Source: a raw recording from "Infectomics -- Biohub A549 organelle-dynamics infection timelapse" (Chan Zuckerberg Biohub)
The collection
Live human lung adenocarcinoma A549 cells carrying a fluorescent organelle reporter and a viral-infection sensor were filmed by light-sheet and label-free microscopy, to follow organelles with and without flavivirus infection. With this marker there are 6 uninfected fields (A1) and 6 Zika virus fields, MOI 5 (A2). Nobody chose this recording for what it shows; it may be uneventful.

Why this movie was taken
It is an uninfected control, with no virus or vehicle added. Top: fluorescence, green = SEC61B (endoplasmic reticulum), magenta = mCherry infection sensor. From general knowledge, such sensors are ER-anchored and move into the nucleus when viral protease cuts them. Bottom: label-free phase of the same field, one plane. 66 frames, 30 min apart, about 3.5 to 36 h after the other wells were infected (the archive's time is taken as the first frame); 0.186 µm per pixel. Four frames are empty and shown black. Fluorescence is a projection that may not span the cells' depth, reduced in size, gamma 0.7, fixed contrast; bright parts can saturate. Bleaching, drift and focus are uncorrected. Fields of one well can overlap.

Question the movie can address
Without virus, how do the cells, their ER marker and the sensor signal look and behave over this period, and does anything change?

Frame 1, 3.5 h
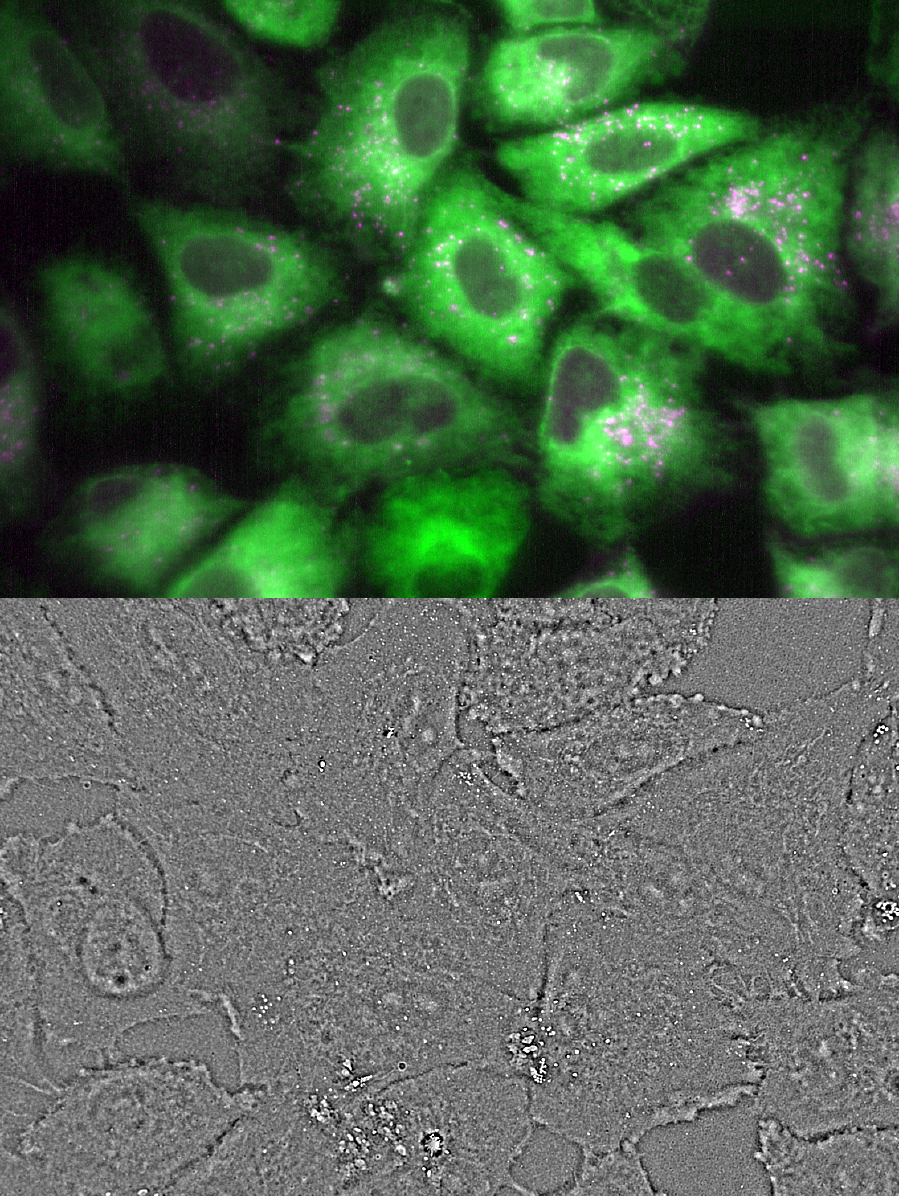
These A549 cells are a spread, nearly confluent epithelial layer in which the ER can be followed through SEC61B, a subunit of the channel that passes newly made proteins into the ER. SEC61B fills the cytoplasm of each cell, is densest around the nucleus and thins toward the edges, as expected where ER sheets give way to peripheral tubules. It is largely excluded from the nuclei but traces some of their rims, because the nuclear envelope is continuous with the ER. Brightness differs widely between neighbours, probably through unequal reporter expression.

The infection sensor should stay on ER membrane until a viral protease frees its mCherry to enter the nucleus, as in a published dengue reporter of this kind [PMC9640912]. Here no nucleus is filled with it; nuclei carry only a faint haze, and the few dots over them may lie above or below. Most visible sensor is in cytoplasmic puncta, clustered in one cell within the indentation of a kidney-shaped nucleus. These are probably lysosomes, since mCherry keeps fluorescing there in other cells [PMC3931630], but no lysosomal marker confirms it.

The cells look healthy: phase shows flat bodies, ruffled margins and some open gaps. This is the baseline against which spontaneous ER change or false sensor activation can be judged.

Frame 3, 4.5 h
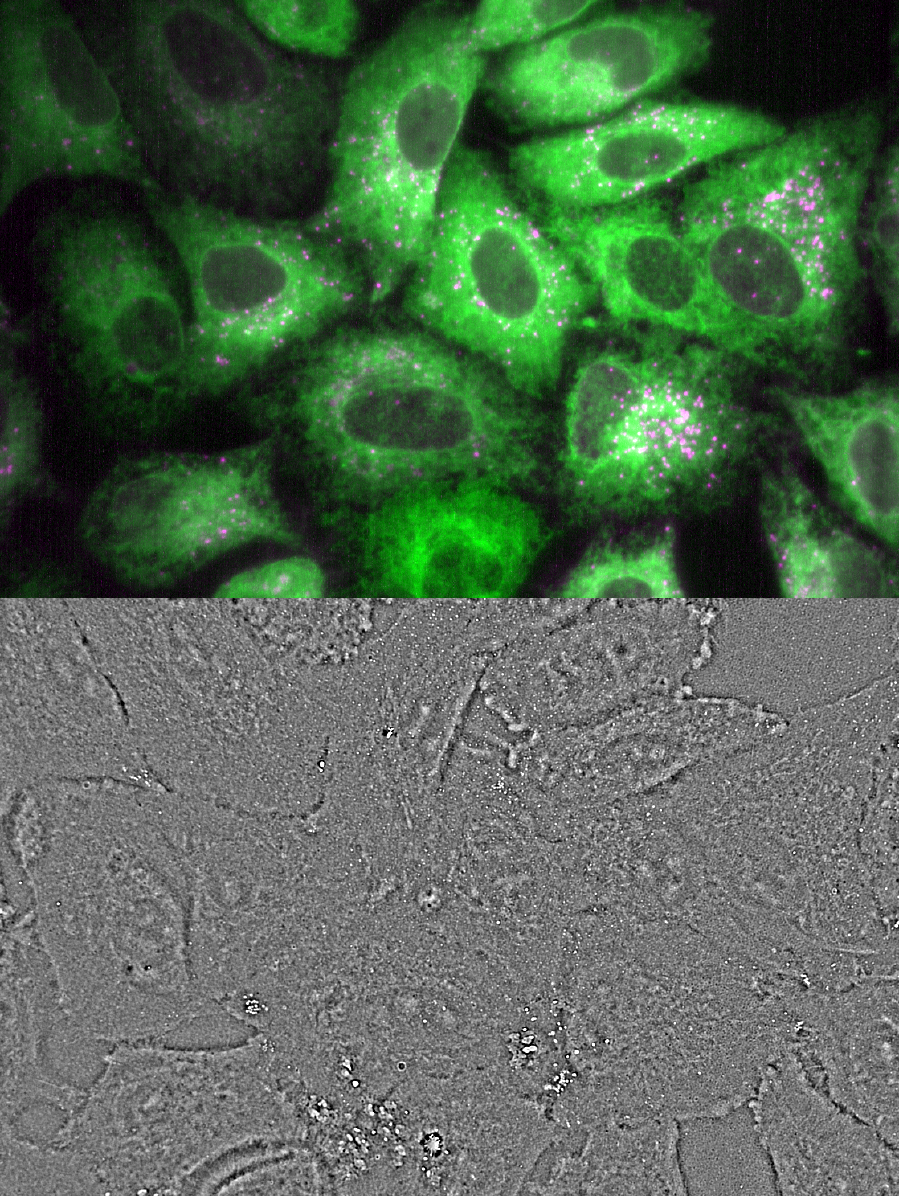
The cells reshape as a normal subconfluent epithelium would, but their shared movement is not migration. Between 4.0 and 4.5 h almost every cell shifts together by about 3 µm, and fields elsewhere on the plate shift the same way, so this is stage drift rather than collective crawling. Local changes stand out against it. The cell at the left side broadens, with its nucleus now clearly outlined by SEC61B, and one at the bottom edge draws back over both half-hour steps, leaving a curved, thick phase margin that could mean retraction or early rounding.

SEC61B now resolves into a lacy peripheral network in several cells, which was blurred before; sharper focus explains this better than ER remodelling.

The sensor puncta remain cytoplasmic but rearrange. In the cell with the kidney-shaped nucleus the cluster loosens into separate dots, and in the large neighbour above it they spread along one side of the nucleus. This suits mobile vesicles carried on microtubules, such as lysosomes, though better focus also separates them. No nucleus fills with mCherry, so there is no false activation so far.

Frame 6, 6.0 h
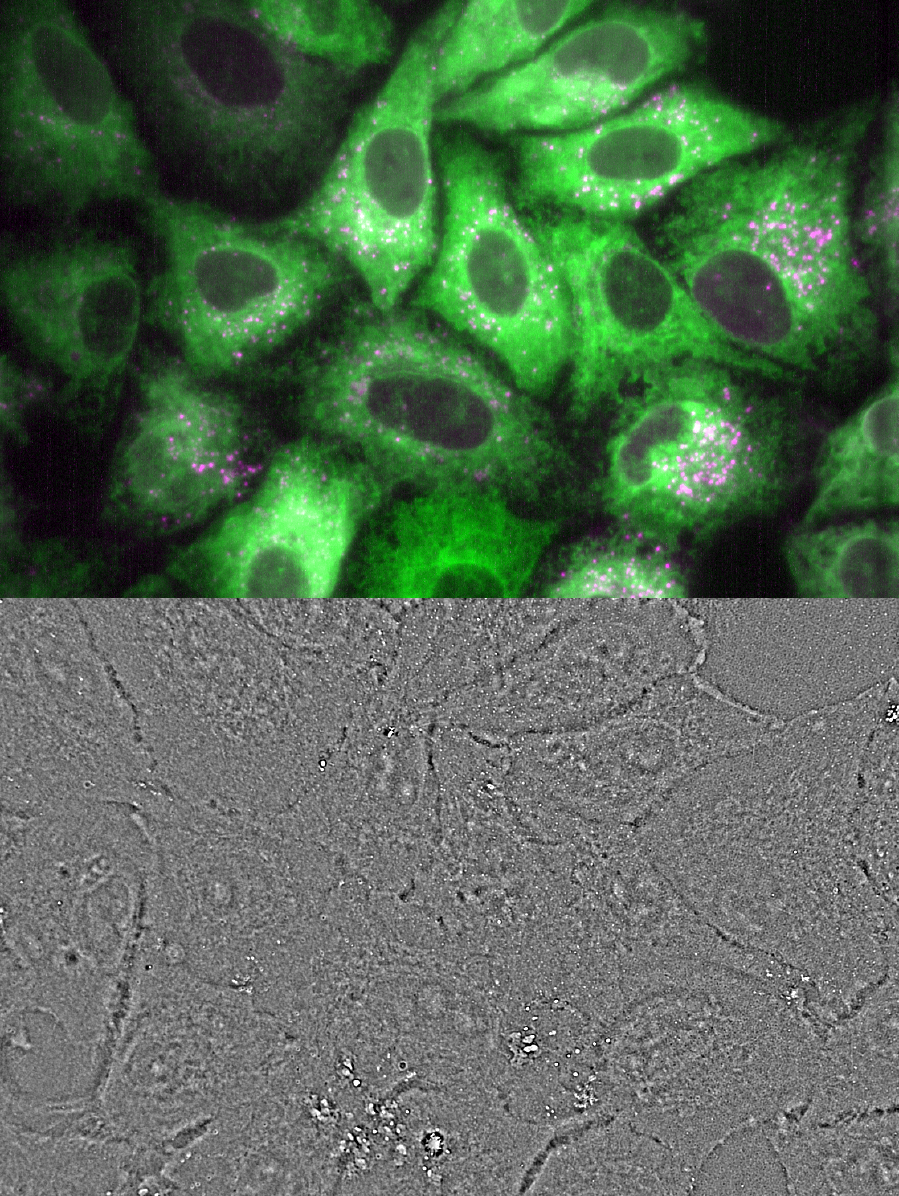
The layer keeps rearranging by crawling and shape change. The cell at the bottom edge that had drawn back now advances into the field, bringing its nucleus into view. Its earlier retraction was therefore temporary and not rounding for division. Its neighbour to the left moves up ahead of it, and the gap beside that neighbour closes in phase. The upper-middle cell instead slides down and tapers to a point. Since neighbours move in different directions, these are individual movements, probably driven by actin protrusion, contraction and changing adhesion.

Nuclei deform too. The large central one tilts, and the kidney-shaped one curves further around a dense SEC61B region packed with sensor puncta. That pocket probably holds the centrosome, where microtubules gather ER and lysosome-like vesicles, but neither centrosome nor microtubules are labelled.

ER organisation is otherwise unchanged. The sensor remains punctate and cytoplasmic; the faint tint in dim nuclei was already present, so nothing suggests false activation.

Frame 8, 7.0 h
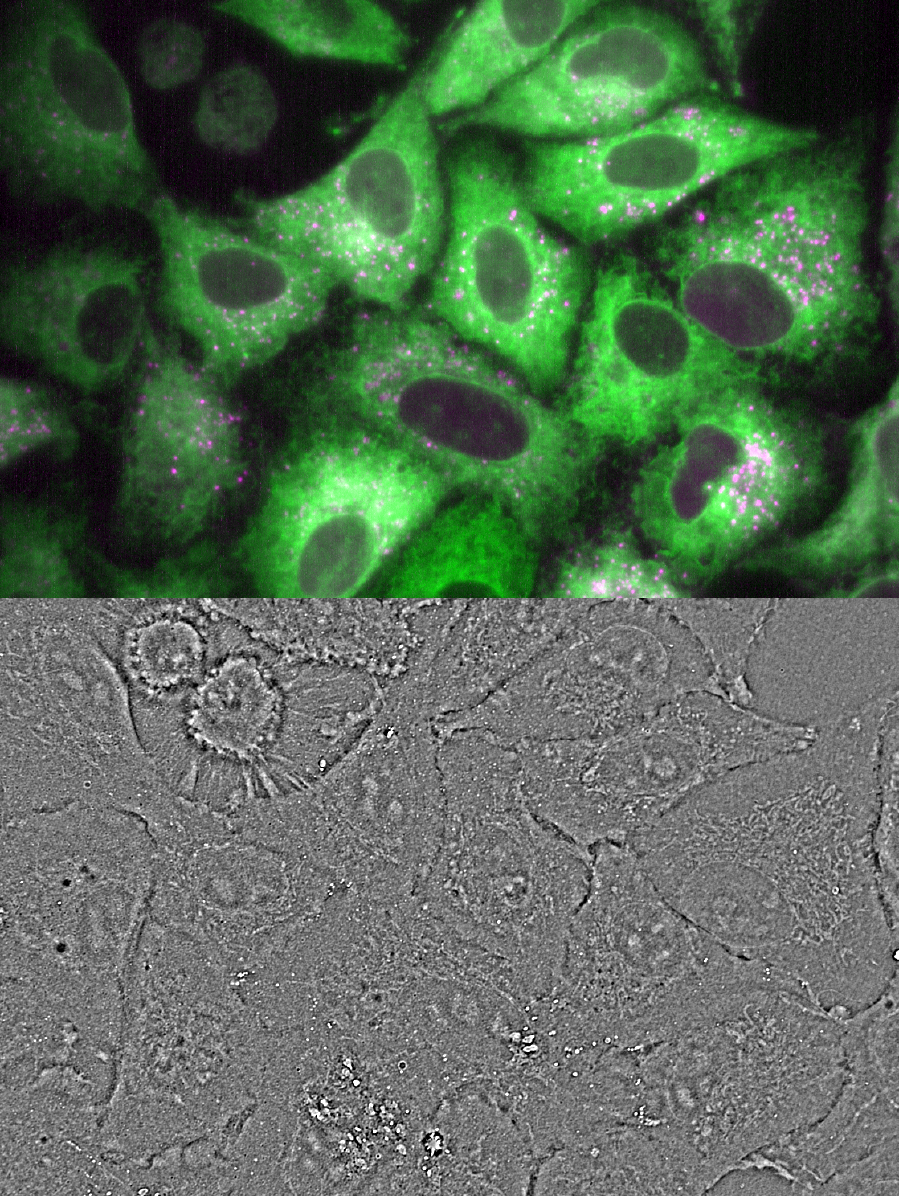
The dim upper-left cell has most likely divided. At 6.0 h it is flat with an intact nucleus. By 6.5 h it is still spread, but the SEC61B-poor nuclear area and its faint sensor tint are nearly lost, as expected if the nuclear envelope has broken down and nuclear and cytoplasmic contents have mixed. By 7.0 h two round bodies stand in its place, with thin fibres still reaching to the old cell border. Such retraction fibres keep rounded mitotic cells tethered in other cultures. The bodies are unequal and bleb-edged, so cell death is not excluded, though blebbing is also common in cytokinesis; respreading with new nuclei would settle it. Neither chromosomes nor a cleavage furrow was seen.

Beside the vacated area, the tapered cell pulls in its point and broadens, while the bottom cell keeps advancing. Elsewhere SEC61B keeps its perinuclear and lacy pattern. Sensor puncta stay cytoplasmic, with no nuclear filling.

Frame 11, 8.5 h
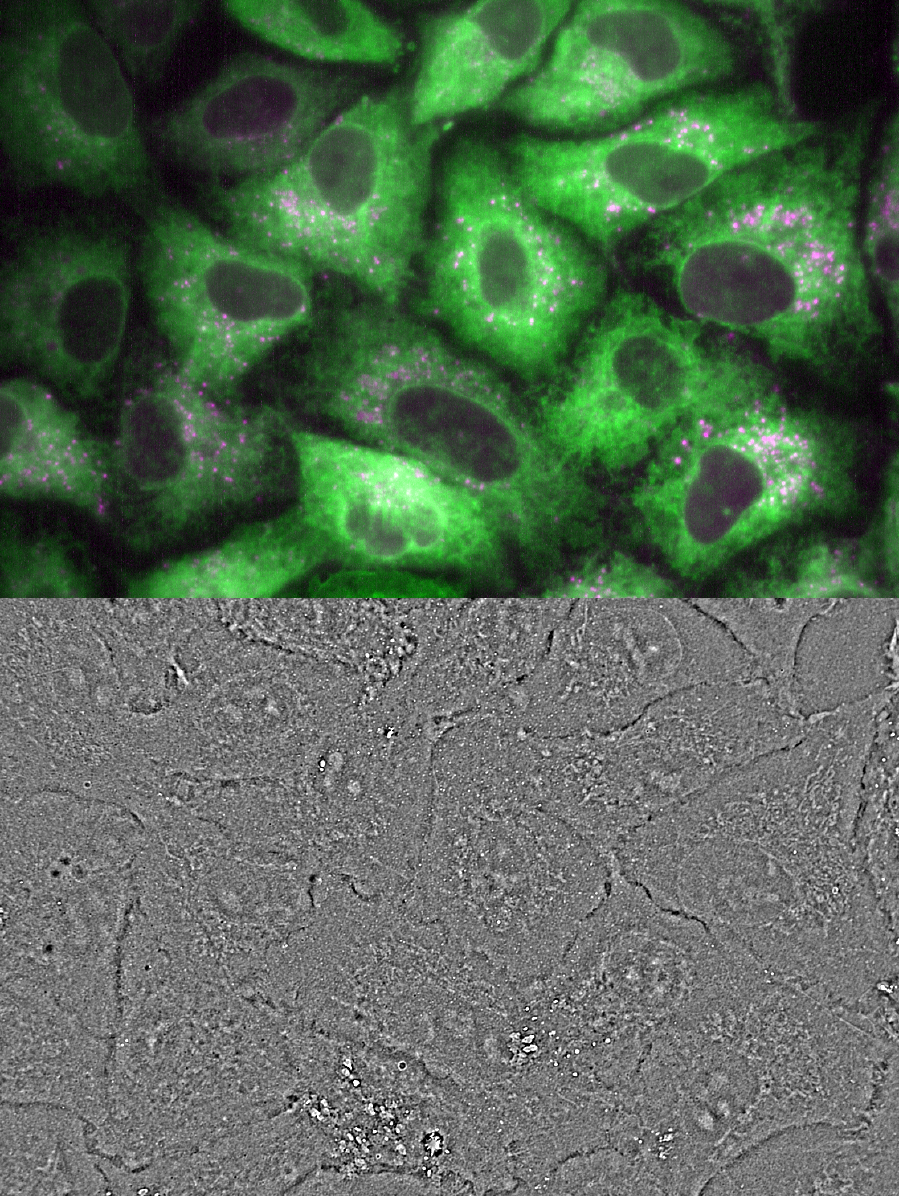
The division is now confirmed: both round bodies respread as interphase-like daughters, which rules out death. By 7.5 h the lower one has flattened around a new nucleus and its sibling lies at the top edge. By 8.5 h the lower daughter has a smooth oval nucleus with nucleoli in phase, and it shares the vacated space with advancing neighbours. SEC61B outlines and is excluded from this nucleus, as expected once ER membrane has rebuilt the envelope. The faint sensor tint lost before division is back inside it, perhaps a small soluble mCherry pool re-imported, but it is no brighter than in other dim cells, so this is not activation.

Interphase nuclei also deform reversibly. The kidney-shaped one loses its indentation, while the bright bottom cell's nucleus is notched, partly smooths, then becomes lobed beside dense ER. Cytoskeletal forces are a likely cause; with the cell still spread, nothing else indicates apoptosis. Sensor puncta remain cytoplasmic.

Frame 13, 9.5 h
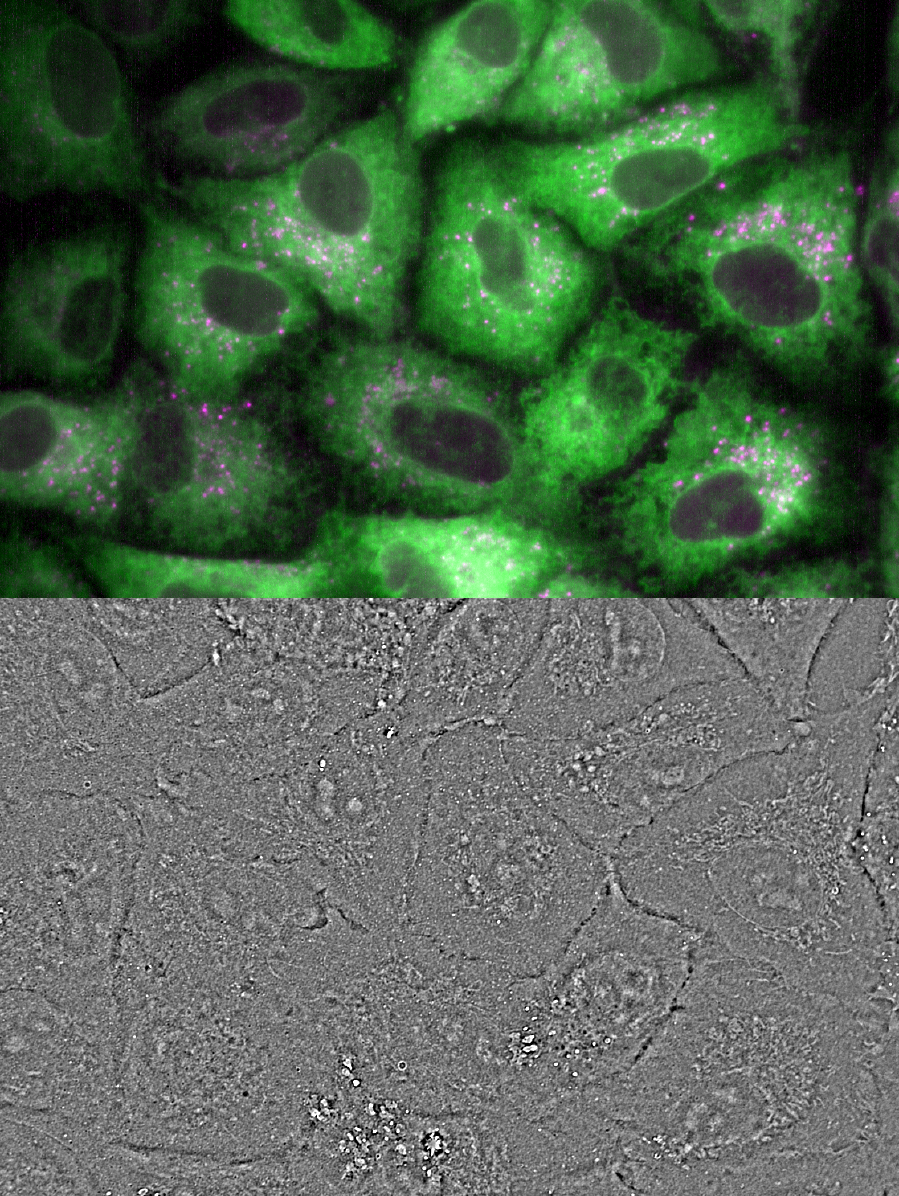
The layer is still remodelling by local contraction and crawling, and two nuclei show how such forces may act on the cell interior. The bright bottom cell withdraws toward the lower edge, and its lobed nucleus is a smoother oval by 9.0 h. That recovery strengthens the case for reversible deformation rather than apoptotic fragmentation. Meanwhile the central cell's oval nucleus gains a waist by 9.0 h and remains notched at 9.5 h, still outlined by SEC61B, so the ER-nuclear envelope probably stays continuous as it bends.

To its lower right, the cell with the lacy ER narrows. Its far margin pulls away from the neighbour, exposing a gap in fluorescence and a thick phase border. Its ER retracts with the cell yet keeps its meshwork, so this is a change of cell shape rather than ER collapse. The neighbour's nucleus turns while its sensor puncta stay grouped on one side.

The lower daughter remains flat and interphase-like. Sensor puncta stay cytoplasmic, with no nuclear filling.

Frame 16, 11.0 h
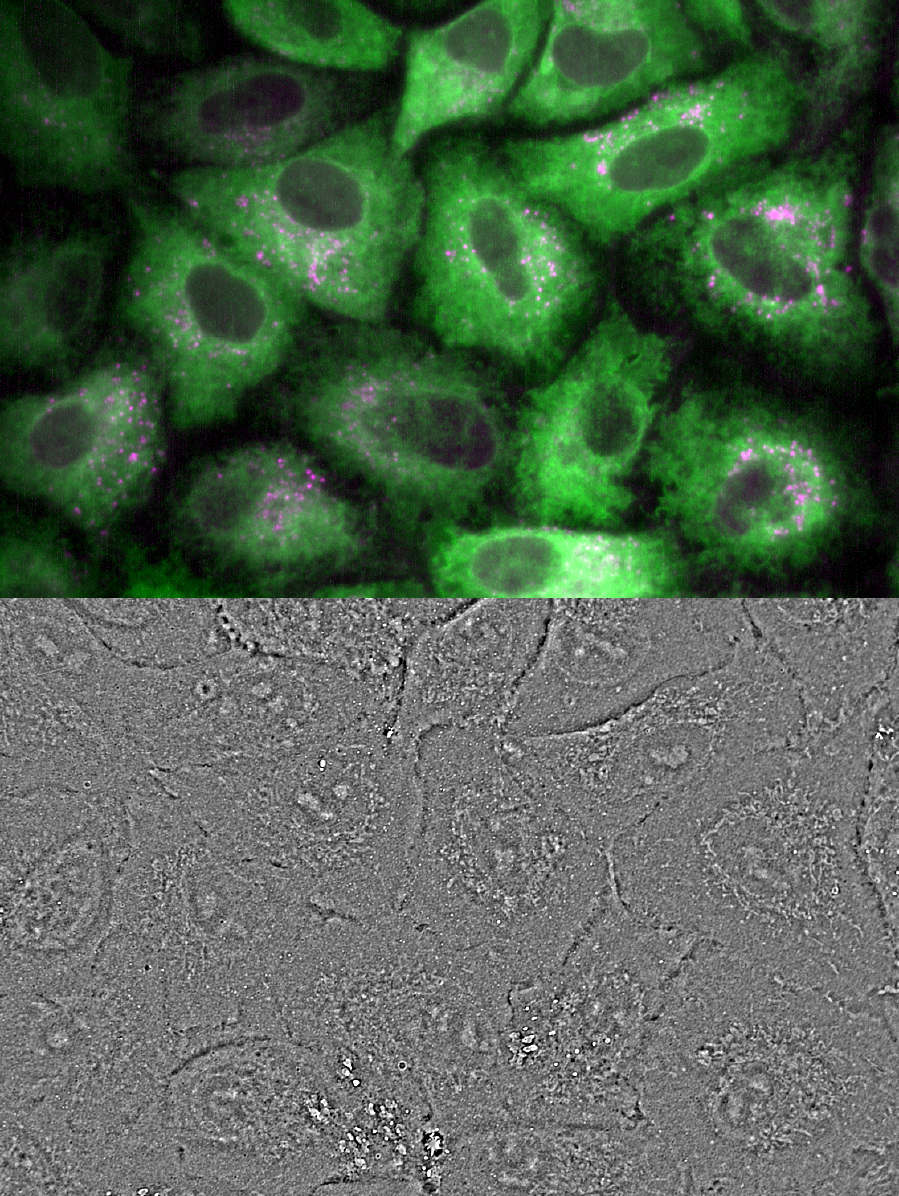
Local contraction now separates cells in the lower left. The dim cell there detaches from its left neighbour by 10.0 h and keeps compacting to 11.0 h, leaving a widening dark gap in fluorescence and a thick curved phase margin. It still has a nucleus with nucleoli in phase, so this is retraction rather than visible mitosis. The left neighbour crawls further into view, and the bright bottom cell shifts away from them while its nucleus becomes a smooth oval.

Nuclei keep bending without breaking up. The lower-right nucleus regains its indentation by 10.5 h, with ER and sensor puncta packed alongside, which fits repeated deformation near a probable centrosomal pocket. The central nucleus varies and again has a waist at 11.0 h. In the large right-hand cell, scattered puncta gather into a tight cluster by 10.5 h, probably by vesicle transport.

By 11.0 h SEC61B partly veils three nuclei, probably ER above or below them, or a focus change, rather than envelope rupture. No nucleus fills with sensor.

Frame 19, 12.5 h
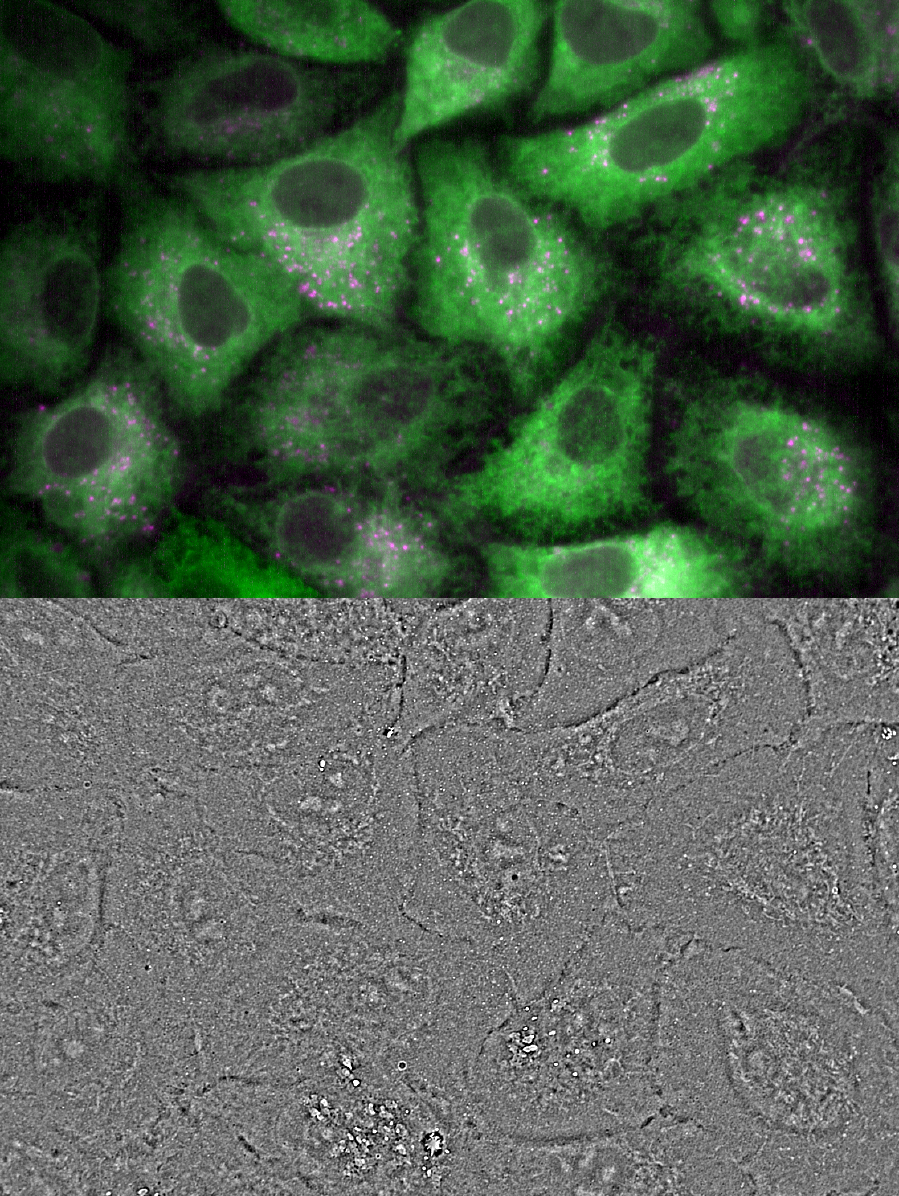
The central cell resolves its nuclear waist. At 11.5 h its nucleus is a large lobe joined to a small one; the small lobe is faint under SEC61B at 12.0 h, and by 12.5 h one compact oval remains, with ER and sensor puncta where the lobe lay. The lobe was probably drawn back as local squeezing eased, although ER above it could hide a remnant. The lower-right nucleus also loses its indentation. The right-hand nucleus looks narrower, but SEC61B over it has more than doubled since 9.5 h, so puncta-rich ER overlying it, or a focus change, explains this better than real shrinkage.

The lacy-ER cell reverses its earlier contraction, widening toward the bottom cell and the dim cell on its left, mostly by 12.0 h. Its ER meshwork follows into the new edge, as expected if tubules extend with the cytoskeleton. The dim lower-left cell ends its compaction by crawling down and right, with an intact, clearer nucleus.

The right-hand puncta cluster disperses again, so it was transient. All puncta remain cytoplasmic, with no sensor activation.

